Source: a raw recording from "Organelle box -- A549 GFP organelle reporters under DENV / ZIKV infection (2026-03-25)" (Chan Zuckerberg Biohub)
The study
Live A549 human lung adenocarcinoma cells, each well carrying one GFP-tagged organelle marker, were imaged in 3D every 6 hours on a spinning-disk confocal. There were four conditions: two uninfected wells, a Dengue-virus well and a Zika-virus well. The collection allows organelle markers and label-free images to be compared with and without infection.

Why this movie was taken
It is one field from uninfected control well B4, one of 17 uninfected fields with this marker (wells A4 and B4); the others are 9 Dengue and 9 Zika fields. It was not chosen for any event and may be uneventful. Left panel: GFP-tagged SLC3A2, a plasma membrane marker, as a maximum projection that may not span the cells' whole depth, shown with gamma 0.7; the brightest parts can saturate. Right panel: label-free phase of the same field, one plane. Scale 0.353 µm per pixel. Only 4 frames, at 0, 6, 12 and 18 h after the first, so cells can move, divide or detach unseen between frames. No virus was added here, and no channel reports infection. No correction for bleaching, drift or focus was added.

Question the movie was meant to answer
Without virus, how do cell number, position, shape and the SLC3A2 signal compare between time points over 18 h, as a baseline for the infected wells?

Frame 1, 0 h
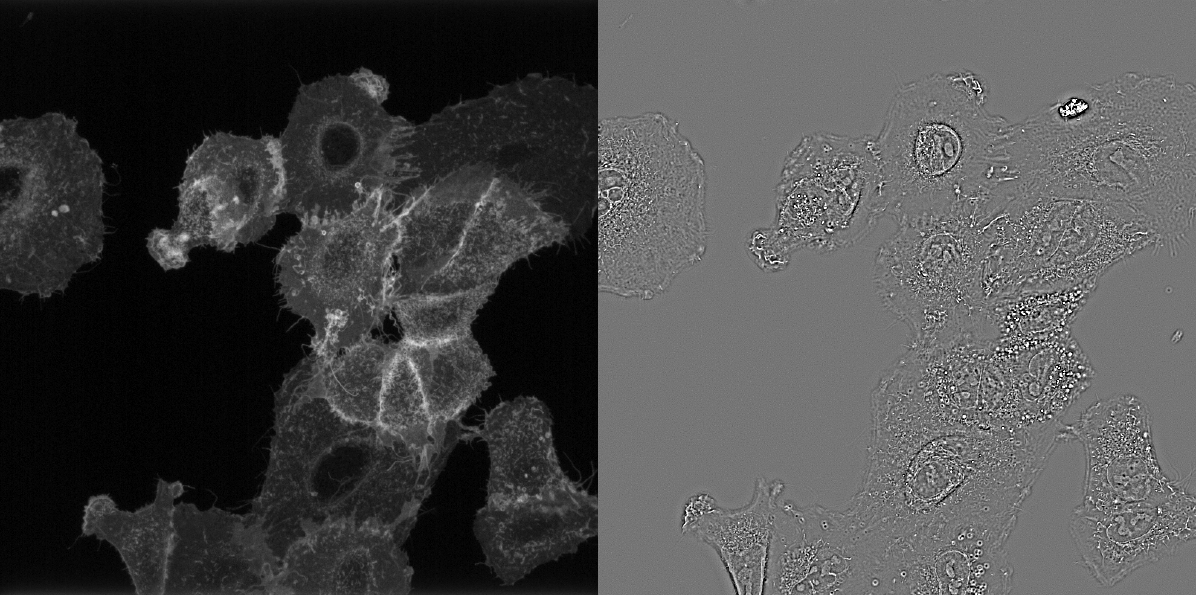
These A549 cells, an epithelial line from a human lung adenocarcinoma, are spread and attached in a loose island with open substrate around it. SLC3A2 (CD98 heavy chain) is a single-pass glycoprotein. From other work, it pairs with light chains such as LAT1 to bring amino-acid exchangers to the surface, and it binds β-integrins, linking nutrient uptake to adhesion. Here its GFP tag outlines plasma membrane: it marks fine surface texture, filopodia and ruffled protrusions, and is strongest where compact cells abut. Two membranes meeting side-on, often as tall walls, probably explain much of that brightness, so it need not mean local enrichment.

The large, flat cells are dimmer than their packed neighbours, probably because their membrane is spread thin, though expression may also differ. Their nuclei exclude the marker, and the dark disc suggests the projection misses some membrane above. Finger-like projections overlap neighbouring cells, and ruffled lobes at free edges suggest motility, which one frame cannot prove. Phase shows intact nuclei with nucleoli, granules or vesicles clustered in several compact cells, and no clearly rounded mitotic cell.

With no virus added, the next 18 h will show how much ordinary growth, migration and membrane remodelling change this picture, the baseline for Dengue and Zika wells.

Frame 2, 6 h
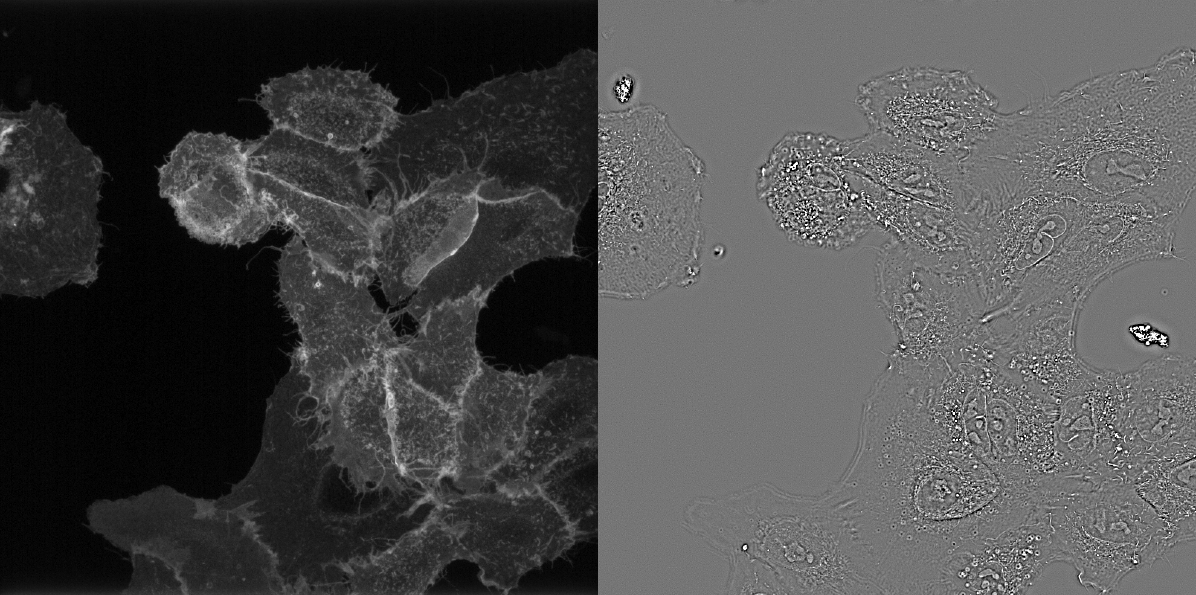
The island has tightened and rearranged, as expected of motile, adhesive epithelial cells. The lower-right pair, joined to it by only a few fine projections at 0 h, now lies in a continuous sheet with its neighbours, and a further cell shows at the field edge beside it; spreading, migration or both closed the gap. The compact cells nearby have flattened, and one extends a fringed, SLC3A2-marked lamella over part of the large cell's nucleus. Several of their borders are thinner and dimmer while the cell bodies beside them keep their brightness. That fits the idea that tall membrane walls made the borders bright and argues against bleaching as the main cause, though focus could contribute.

At the upper edge, several textured, elongated cells now fill the region held by the broad flat cell with the dark nuclear disc. Two share a long straight border, with parallel nuclei on either side of it. They could be daughters of an unseen division, possibly of that flat cell, or cells that moved in; a 6 h gap cannot decide, and the disc is no reliable identity tag because it depends on cell shape and sampled depth. A smooth, bright-edged SLC3A2 patch farther in is probably a lamella overlapping a neighbour. Below, a cell has spread a broad, thin lamella onto open substrate, while the isolated cell barely moved.

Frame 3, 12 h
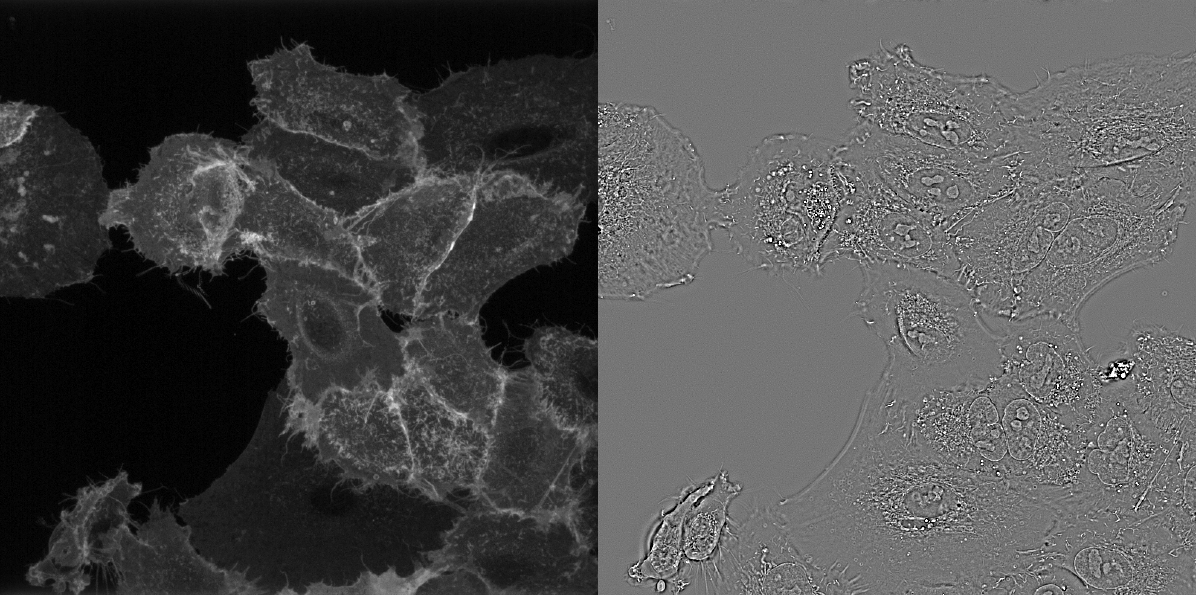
The island keeps rearranging by spreading and exchanging contacts. The compact cell at its left tip has flattened and extended a short, narrow process that meets the formerly isolated cell and, in projection, appears to overlap its edge. Its neighbour below has gone from finely textured to smooth, with a dark nuclear oval, as expected if it thinned and its surface folds were drawn into a wider spread. Similar ovals now show in other flat cells, including the one at upper right, so sampled depth may contribute.

The bright-edged patch has given way to a border between two cells with adjacent nuclei, suggesting that an overlapping lamella withdrew or resolved into a junction. Compact cells remain richly textured. At the right edge a compact, fringed cell now stands beside a notch of open substrate where the sheet had a smoother margin at 6 h; it may be a resident that contracted or a cell that moved in.

At lower left, two small, narrow cells lie side by side with fine peripheral projections, close to where a broad lamella lay at 6 h. Their steep edges in phase show that they are still thick and poorly spread. They are probably recent daughters, though migration into the field is possible.

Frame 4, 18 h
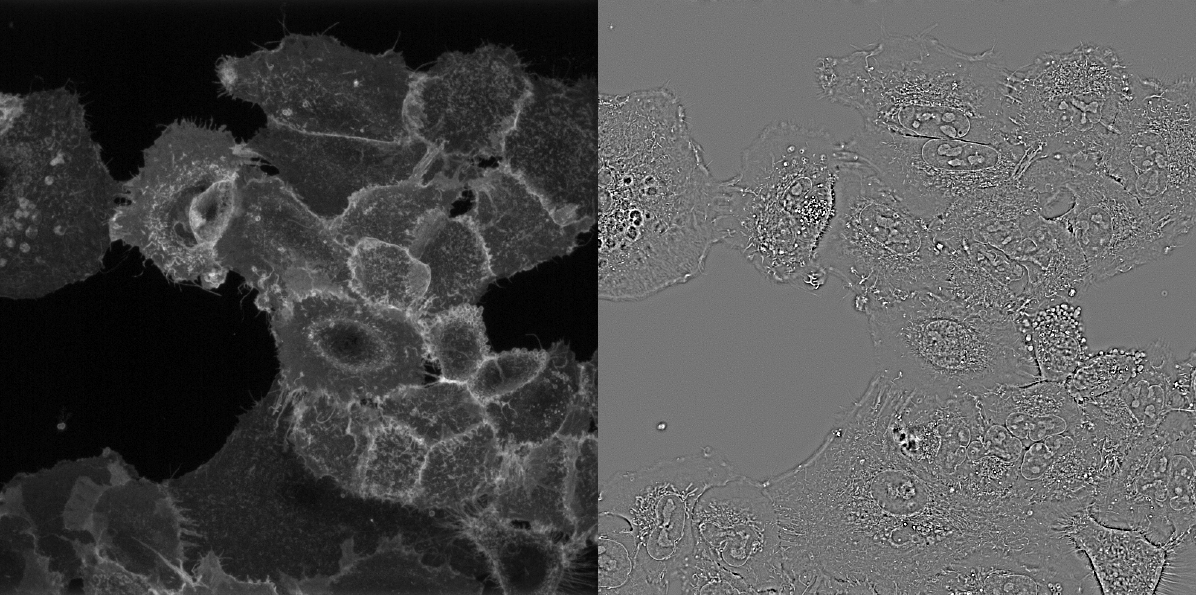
The island now holds more, smaller cells, and its contacts have been remade. The long, bright border seen at 12 h is gone: where two cells met along it, about four now lie, one with a rounded outline partly overlapping its neighbours, and small gaps bridged by SLC3A2-marked fibres have opened nearby. Below, four closely set nuclei occupy the area of the textured pair, and at upper right two textured cells, each with its own nucleus, hold the ground of the single broad, dim one. Visible cells rise from about 21 to about 28 in this interval, so unseen divisions are probable, though inward migration could contribute and no mitosis was caught. Two small, granule-rich cells beside the centre may also be recent daughters.

At lower left, broad, overlapping cells lie where the narrow pair was; two have neighbouring nuclei, consistent with daughters respreading. At lower right, a cell has drawn in its edges, leaving probable retraction fibres. The formerly isolated cell now holds a cluster of phase vacuoles, the largest about 5 µm across, and about ten rounded SLC3A2 bodies, far more than the few bright ones at earlier times. They may be endosomal or macropinocytic.

Thus, without virus, borders, texture, vacuoles and local brightness change substantially within 6 h, so none alone would indicate infection.

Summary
These A549 cells behave as a loose, motile, growing epithelial sheet: they spread on the substrate, hold onto neighbours and keep renegotiating their contacts. SLC3A2-GFP shows the surface membrane involved: filopodia, ruffles, fine texture and cell borders. From other work, SLC3A2 carries amino-acid exchangers to the surface and binds β-integrins [PMC10562705], but neither function is measured here.

At 0 h the island has compact, bright-bordered cells among broad, dim ones, with a separate pair at lower right. By 6 h that pair has joined the island, and several compact cells have flattened. By 12 h the cell at the left tip has reached the formerly isolated cell, and two narrow cells have appeared at lower left. By 18 h there are more, smaller cells at the centre and upper right, small gaps have opened, and a lower-right cell has pulled in its edges. One large, flat, dim cell region persists below the centre throughout. Adjacent small cells and close-set nuclei suggest division, but no mitosis was caught.

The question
The movie answers it partly. By approximate count, visible cells rise from about 17 at 0 h to about 20, 21 and 28 at 6, 12 and 18 h, and cells cover about 48% of the field at first and 69% at the end. A549 cells elsewhere divide about every 21 h [PMC4964947], which would give a roughly 1.8-fold rise in 18 h, so division could explain the gain, although entry across the field edge cannot be separated. Positions and contacts change in every interval, while the formerly isolated cell hardly moves. Shapes shift both ways: flattening at 6 and 12 h, but compact cells and a retracted cell at 18 h. SLC3A2 remains at the surface throughout. Its summed signal rises by about half because more of the field is covered; mean signal per covered area stays within about 10% of its starting value, so no bleaching loss is evident. Texture and border brightness vary with cell shape, overlap and probably sampled depth. Two fields from the other uninfected well also fill in, from about 42 to 68% and 54 to 79%, with signal per covered area rising 13 to 20%. Fields of one well may overlap, so a baseline range needs all the usable uninfected fields, compared by well.

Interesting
1. The formerly isolated cell carries two compact, bright SLC3A2 bodies at 0 h, irregular patches with a few phase vacuoles at 6 h, patches at 12 h, then about ten rounded bodies and a cluster of larger vacuoles at 18 h, only some of which coincide. This could be macropinocytosis or endosomal swelling. Confidence is moderate that the bodies are internal, low for their origin. Dextran uptake with Rab5, Rab7 and LAMP1 markers, imaged every few minutes, would test it.

2. The left-tip cell has a bright membrane fold beside its nucleus at 12 h and an SLC3A2-rimmed oval at 18 h. In phase, granules fill the oval's area, which argues against an empty vacuole, and two nucleus-like outlines lie beside the fold at 12 h. It may be a folded or overlapping edge, a second cell lying on or in the first, or part of a binucleate cell. Confidence is low. The original z-stack, plus a nuclear and a cytoplasmic dye, would distinguish these.

3. Compact cells are richly textured, whereas broad cells are smoother and dimmer. Microvilli and folds may store membrane that spreading consumes. Confidence is moderate for the association, low for the cause. Live membrane and actin imaging on micropatterns of different areas, with total SLC3A2 summed per cell, would separate thinning from expression.

